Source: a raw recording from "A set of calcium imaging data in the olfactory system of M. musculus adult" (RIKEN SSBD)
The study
The authors use in vivo two-photon GCaMP imaging at several stages of the adult mouse olfactory system (sensory neurons, their axon terminals in glomeruli, mitral/tufted cells) to compare activity during nasal airflow and during odors.

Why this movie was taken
It is one of a series of short scans of the dorsal olfactory bulb in an anesthetized mouse, and several share this caption. GCaMP3 reports calcium in mitral/tufted cell dendrites in glomeruli. No odor is listed; sniff times are unknown and no breathing trace is supplied. Both panels show the same 509 x 56 µm strip, 0.66 µm per pixel. Top: gray fluorescence, fixed contrast, lightly smoothed. Bottom: dF/F against the whole-movie mean, 5 µm blur: black no change, red +12%, yellow +32%, white +60% or more, blue -10%, cyan -20%. Because the baseline is the movie's own mean, colors show deviations from average, not from rest. There are 120 frames, 0.061 s apart, 0.0 to 7.3 s, without motion or bleaching correction. No glomerulus or cell is labeled. The recording was not chosen for its content and may be uneventful.

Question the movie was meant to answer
Without a listed odor, does calcium in mitral/tufted dendrites change over time, where in the strip, and with any regular timing?

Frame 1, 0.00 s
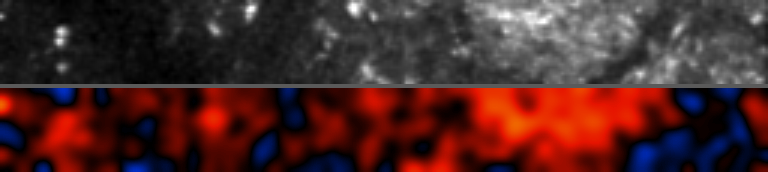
Mitral and tufted cells, the output neurons of the olfactory bulb, each send an apical dendrite into a glomerulus, where it branches into a tuft and receives glutamate from sensory axons that share one odorant receptor. Local interneurons limit and time this drive. When the tuft is excited, calcium enters and GCaMP3 brightens, following spikes and synaptic input with a lag and a decay of one to a few hundred milliseconds; in solution at 37 °C it releases calcium with a half-time of about 0.13 s [PMC4630588]. Other work attributes rhythmic sensory-neuron activity without odor at least partly to mechanical sensing of airflow, so some glomeruli follow breathing without an added odor [PMC7378796]. This scan can test for such rhythmic activity, although without a breathing trace it cannot tie it to sniffs.

At the start, one broad patch of dense, well-labeled neuropil, roughly 100 µm across and so probably a glomerulus, already holds a calcium signal about 6-17% above its own movie average. The labeled neuropil across a dark gap, perhaps a vessel or glomerular border, sits near or slightly below its average. That contrast argues against uniform bleaching as the whole explanation and suggests that the two tuft populations are in different states. The sparsely labeled remainder is noisy but on average 3-5% high, so part of the patch's excess may be shared by the whole field. A single frame cannot say whether the patch's calcium is rising or decaying.

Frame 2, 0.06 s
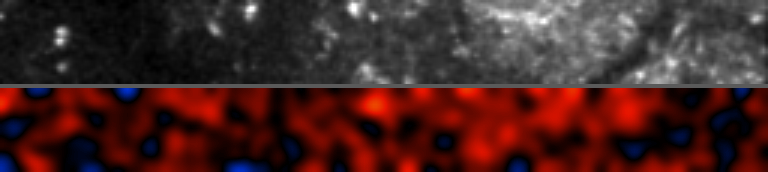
The tuft patch has lost about half of its excess calcium signal within a single 61 ms scan. Its GCaMP3 signal falls from an average of about 12% to about 6% above its movie average, and the drop runs across the patch rather than along one dendrite. A shared fall fits a tuft population whose common sensory drive has just ended, leaving calcium to be pumped out and the indicator to release it. The step is brisk but possible: at body temperature GCaMP3 releases calcium with a half-time of about 0.13 s [PMC4630588], so it can lose over a quarter of its distance to rest in one scan, and true rest may lie well below the movie average.

The neuropil across the dark gap moves the other way, from slightly below average to about 2% above it, while the sparsely labeled remainder does not change. A uniform dimming would not do that. A small axial shift with pulse or breathing still could, although it would have to spare the small bright structures elsewhere. Only a continued decline would establish a decay.

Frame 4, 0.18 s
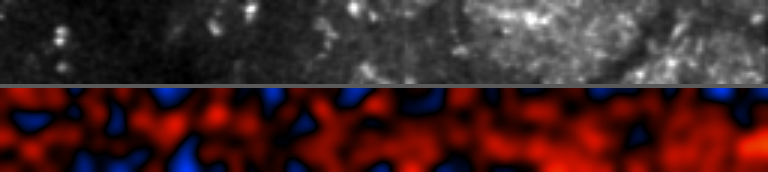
The tuft patch stops losing calcium signal and begins to regain it. Its GCaMP3 signal bottoms out near 1-2% above the movie average at 0.12 s, then returns to about 5% one scan later. The change is shared by the whole patch, so photon noise in single structures does not explain it; the tufts may have finished one decay and begun a new excitation, or the tissue may have moved slightly.

The neuropil across the gap goes its own way. Its signal has climbed through three successive scans to about 7% above average, having started in the part nearest the gap's lower end and spread. A rise shared by one population over 100-200 ms would fit sensory axons beginning to excite those tufts, with calcium entering as the dendrites depolarize. Because it rises while the patch is at its lowest, the two populations are not driven in step. It is still small, and movement could produce it, so repetition would be needed to call it a response.

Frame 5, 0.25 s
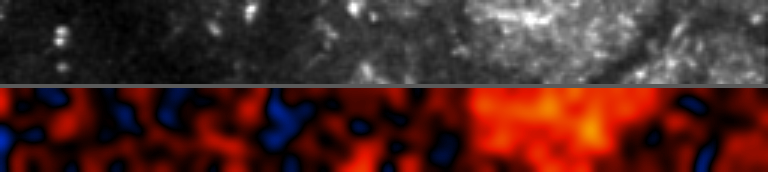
The mitral/tufted tufts in the large glomerular patch now appear to take up calcium together. Within one scan their GCaMP3 signal climbs from about 5% to about 14% above the movie average, 10-20% over most of the patch, filling it and falling off at its border and along the dark gap. That shape fits excitation confined to one glomerulus, where sensory axons, and probably dendrite-to-dendrite coupling, recruit the tufts almost synchronously. GCaMP3 can rise faster than it decays, with a limiting half-time near 35 ms in solution [PMC4630588], so a brief burst could produce this step.

The neuropil across the gap instead turns down, from about 7% to 3% above its average, so it has crested roughly one scan before the patch. Its opposite change argues against whole-field brightening, though axial movement remains possible. The patch has returned to about its level at the start, which might hint at repeated drive, but one return is not a rhythm.

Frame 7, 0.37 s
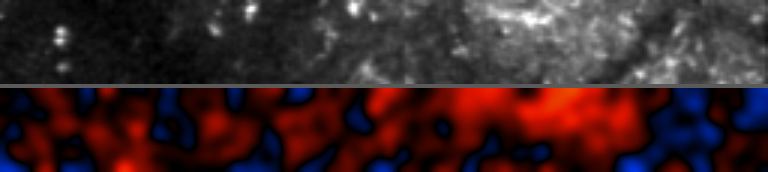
The tufts in the large glomerular patch are losing the calcium signal they gained over successive scans rather than all at once. Their GCaMP3 signal eases from about 14% above the movie average to 11% and then 6%. The excess has therefore outlasted two scans, and about half of it has gone in 0.12 s, as expected if a brief shared excitation is followed by clearance and GCaMP3's unbinding. The upper part of the patch remains high while the lower margin is already near average. The lower margin also started to recover first, so its phase may simply be earlier, and row-by-row scanning would give part of that offset.

The neuropil across the dark gap continues the decline it began while the patch was still rising, from 3% above to about 1% below its average. The two regions now fall together, but their turning points were separate, which a single brightness change of the whole field would not produce. The patch has now peaked once after its starting high, too little to claim a rhythm.

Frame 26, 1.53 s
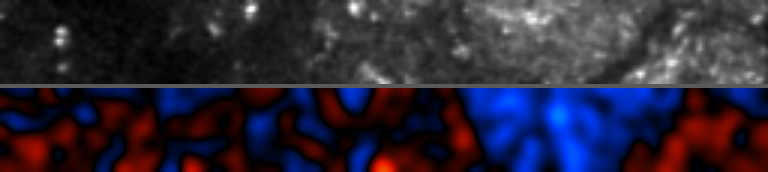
The tufts in the large glomerular patch gain and lose calcium signal repeatedly, about once every 0.36 s, while the level around which they cycle declines. After a low at 0.49 s their GCaMP3 signal peaks at 0.61, 0.98 and 1.35 s, at about 11%, 8% and 3% above the movie average. The lows between deepen from near average to about 7% below, the present state. The swing stays close to 10-14% of average fluorescence after the first cycle, so the rhythm itself has not faded. The slow decline may be a waning extra drive; the sparsely labeled remainder also falls by a few percent, so bleaching or slow focal drift probably contributes.

The interval suits breathing, which paces airflow at 2-4 Hz in anesthetized rodents and entrains calcium in sensory terminals and many tufted cells [PMC7378796]. The neuropil across the dark gap keeps the same period but crests about 0.1 s before each patch peak, at about 3-7% above its average. The falls, spread over about three scans, are brisk but possible for GCaMP3 at body temperature if resting fluorescence lies below the movie average. Breathing-linked tissue movement remains an alternative.

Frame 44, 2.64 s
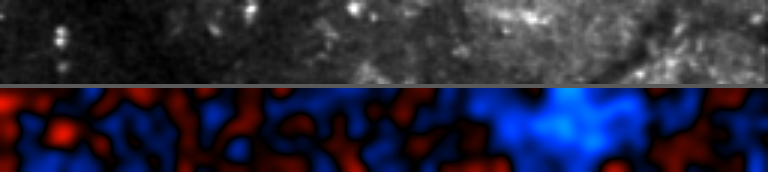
The tufts in the large glomerular patch are still cycling, now around a level slightly below the movie average. A clear peak at 1.72 s reaches about 8% above average; the next two, at 2.08 and 2.45 s, reach only about +1% and -1%. The lows deepen from 5% below at 1.90 s to about 8-9% below at 2.27 and 2.64 s. Both the average level and the swing have therefore shrunk after a strong cycle, as if the tufts receive less drive on each cycle, although slow focal drift or bleaching could lower the average.

The spacing stays at 0.37 s, near 2.7 Hz, while the height varies, as expected for a regular pacemaker such as breathing acting on a variable synaptic response. The neuropil across the dark gap is not a mirror image of the patch. It crests one to two scans before each patch peak, at 1.96 and 2.33 s for example, by about 2-5%, and is falling again as the patch peaks. Other work shows glomeruli can follow airflow at different phases, so this could be synaptic. Unequal axial movement of the two regions could imitate it.

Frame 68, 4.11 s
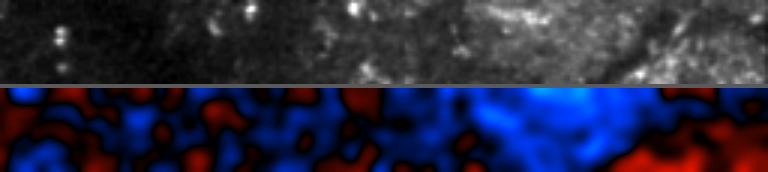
The tufts in the large glomerular patch regain strong cycles, with calcium signal rising and falling together about every 0.36 s. Peaks grow from about 4% above the movie average at 2.82 s to 8% and then 12% at 3.49 s, followed by 8% at 3.86 s, while most lows stay near 8% below. The recovery argues against bleaching or steady focal drift as the reason for the weaker cycles just before, and suggests that the drive or its local inhibition varies from cycle to cycle. The latest cycle rises in two scans and falls over four, which suits a short shared burst followed by clearance.

A separate, much slower event appears in the sparsely labeled region. A compact bright body about 10 µm across, probably a labeled cell body or thick dendrite, brightens from about 2.7 s, reaches some 25% above its average at 3.5 s and is nearly back to average now. A small process on the opposite edge of the strip rises by about 10% near 3.6-3.9 s. Neither follows the 0.36 s cycle, and other small bright structures do not change with them, so local calcium transients are more likely than a focus shift of the field.

The neuropil across the dark gap again crests one to two scans before the patch, falls to about 5% below average as the patch passes its peak, and is recovering now.

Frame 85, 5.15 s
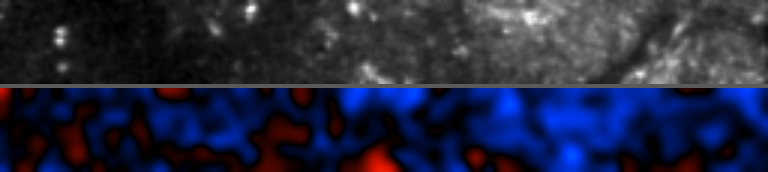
The tufts in the large glomerular patch keep cycling through a weak group of cycles. Peaks at 4.23, 4.60 and 4.97 s reach only about 1-3% above the movie average, while the lows at 4.41 and 4.84 s go to about 9% below; the present low is milder, about 6% below. The beat stays near 0.37 s, so timing is preserved while peak calcium signal is smaller than in the preceding strong cycles.

The neuropil across the dark gap keeps its own timing. It rises to about 4-5% above average late in the patch's trough or early in its rise, then falls as the patch peaks. The repeated lead of about 0.1 s would suit glomeruli driven at different breathing phases, or with different mixtures of mitral and tufted dendrites and local inhibition.

The patch goes from its deepest trough to above average in two scans. That is fast, but GCaMP3's rise can be that quick. As it dims now, its fine tuft texture and the edges of the gap hold their usual contrast and layout, so there is no sign of a different depth coming into focus. The bright body that had brightened near 3.5 s has sunk to about 10% below its average, without following the cycle. A small process on the opposite edge begins to brighten again.

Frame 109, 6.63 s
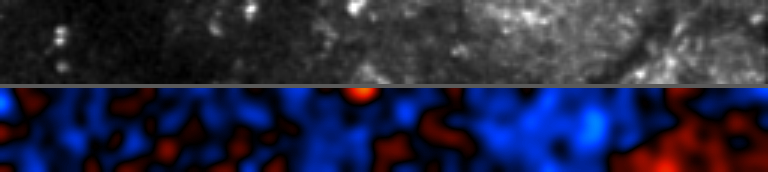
The mitral/tufted tufts in the large glomerular patch hold the same beat while their response strengthens again. Peaks at 5.33, 5.70 and 6.07 s reach about 6%, 0% and 1% relative to the movie average, then the peak at 6.44 s reaches about 8%. The lows stay about 6-8% below, the present state included. Timing has therefore been more stable than amplitude, which suggests a steady pacemaker such as breathing acting through a variable synaptic or inhibitory gain.

The neuropil across the dark gap again crests about 0.1 s before the patch, by about 4-6% at 5.58 and 6.31 s. In a repeating cycle this lead could equally be a lag of about 0.25 s. A stable offset would suit two glomeruli receiving airflow-driven input at different breathing phases.

The patch swings from about 5% below average to 5% above it in one scan at 6.38 s and loses its whole gain in about three. Such a fall is near the limit of GCaMP3 at body temperature but not beyond it, so a movement contribution is possible without being required. The sparsely labeled remainder shows no consistent cycle. The bright body there is rising again, to about 7% above its average, and the small process on the opposite edge brightened by about 10% near 5.3-5.6 s; both are slow and out of step with the patch.

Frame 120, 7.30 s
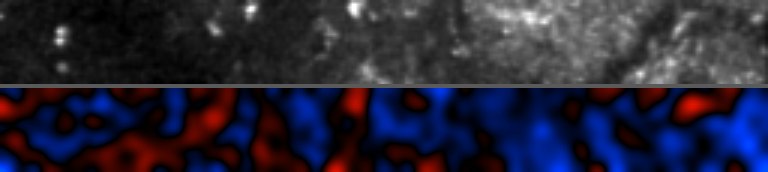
The tufts in the large glomerular patch complete two more cycles and are dimming again as the scan ends. Their GCaMP3 signal peaks at 6.74 s, about 6% above the movie average, and falls to about 5% below at 6.93 s. It then climbs to about 8% above at 7.11 s, holds for one scan and drops to about 3% below in two more. These peaks match the stronger ones of the middle of the scan but not the 11-14% reached in the first 0.6 s, so the rhythm has not run down although the early extra level has not returned.

The neuropil across the dark gap again crests about 0.1 s before the patch, at 4% above average, then sinks to about 5% below as the patch begins to fall. A repeatable offset suits two glomeruli driven by airflow at different breathing phases.

This last fall is nearly as quick as the rise, so a clear burst-and-clearance asymmetry is not present in every cycle. It is brisk for GCaMP3 but not impossible at body temperature. Each swing fills the patch without paired bright and dark edges, as sideways movement would give. The movie thus shows local, regular fluctuation near 2.8 Hz; deciding how much is calcium would still need a breathing trace and a calcium-insensitive label.

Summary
Mitral and tufted cells receive receptor-specific sensory input in their glomerular dendritic tufts, and GCaMP3 reports the calcium that follows. In other work, sensory terminals and many tufted cells follow breathing without odor [PMC7378796].

One tuft patch, roughly 100 µm across and probably a glomerulus, fluctuated as a unit throughout, with 20 peaks after the start, 0.36 s apart (about 2.8 Hz). It averaged 14% above its movie average at 0.25 s and 7% below at 1.53 s. Peaks were strong until about 1.0 s, on a raised level that then declined. They were mostly weaker until 3.0 s apart from one near 1.7 s, strong from 3.1 to 3.9 s, weak to moderate to about 6.2 s, then strong to 7.2 s. Neuropil across the dark gap kept the same period at a fixed offset, cresting about 0.1 s before the patch. Airflow-driven excitation is the likelier cause, with some breathing-linked movement not excluded.

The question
Largely answered. The GCaMP3 signal clearly changes with a regular period near 0.36 s, in the large tuft patch and, at about half the size, in the neuropil across the gap; the sparsely labeled remainder shows no consistent cycle. Late strong peaks argue against bleaching as the cause. Three other scans of the series also show sharply bounded regions cycling at 2.8-2.9 Hz.

Calcium is favored but not proven. Sideways tissue motion stayed below about 0.3 µm, with less than 0.1 µm at the rhythm, and bright structures outside the patches neither blurred nor pulsed appreciably. The falls are brisk but compatible with GCaMP3's unbinding half-time of about 0.13 s at 37 °C [PMC4630588], if resting fluorescence lies some 10-17% below the movie average. Axial movement was not measured directly. Without a breathing trace, the rhythm cannot be assigned to sniffs.

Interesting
1. Peak size waxes and wanes, with strong groups about 3 s apart, while the beat hardly changes. Slow changes in breathing depth, network excitability or blood volume could cause this, as could drifting focus. Two repeats make periodicity uncertain; minutes-long recordings with breathing and vascular signals would test it.

2. Neuropil across the gap leads the patch by about 0.1 s (equally, lags by about 0.25 s), with a nearly constant offset throughout. The boundary between the two phases follows the gap, as expected for two glomeruli with different airflow input, inhibition or cell mixture. Confidence is moderate. Phase should shift with controlled artificial sniffing, and the rhythm should disappear with the nostril blocked, if input is sensory.

3. A compact bright body in the sparsely labeled region brightened slowly by about 25% near 3.5 s and again, more weakly, after 6.3 s. A small process on the opposite edge brightened near 3.8 and 5.4 s. These events last about a second, ignore the 0.36 s cycle and leave other bright structures unchanged, so they are probably local calcium transients in single cells or dendrites. A calcium-insensitive red label or fast volume imaging would separate them, and the rhythm, from movement.

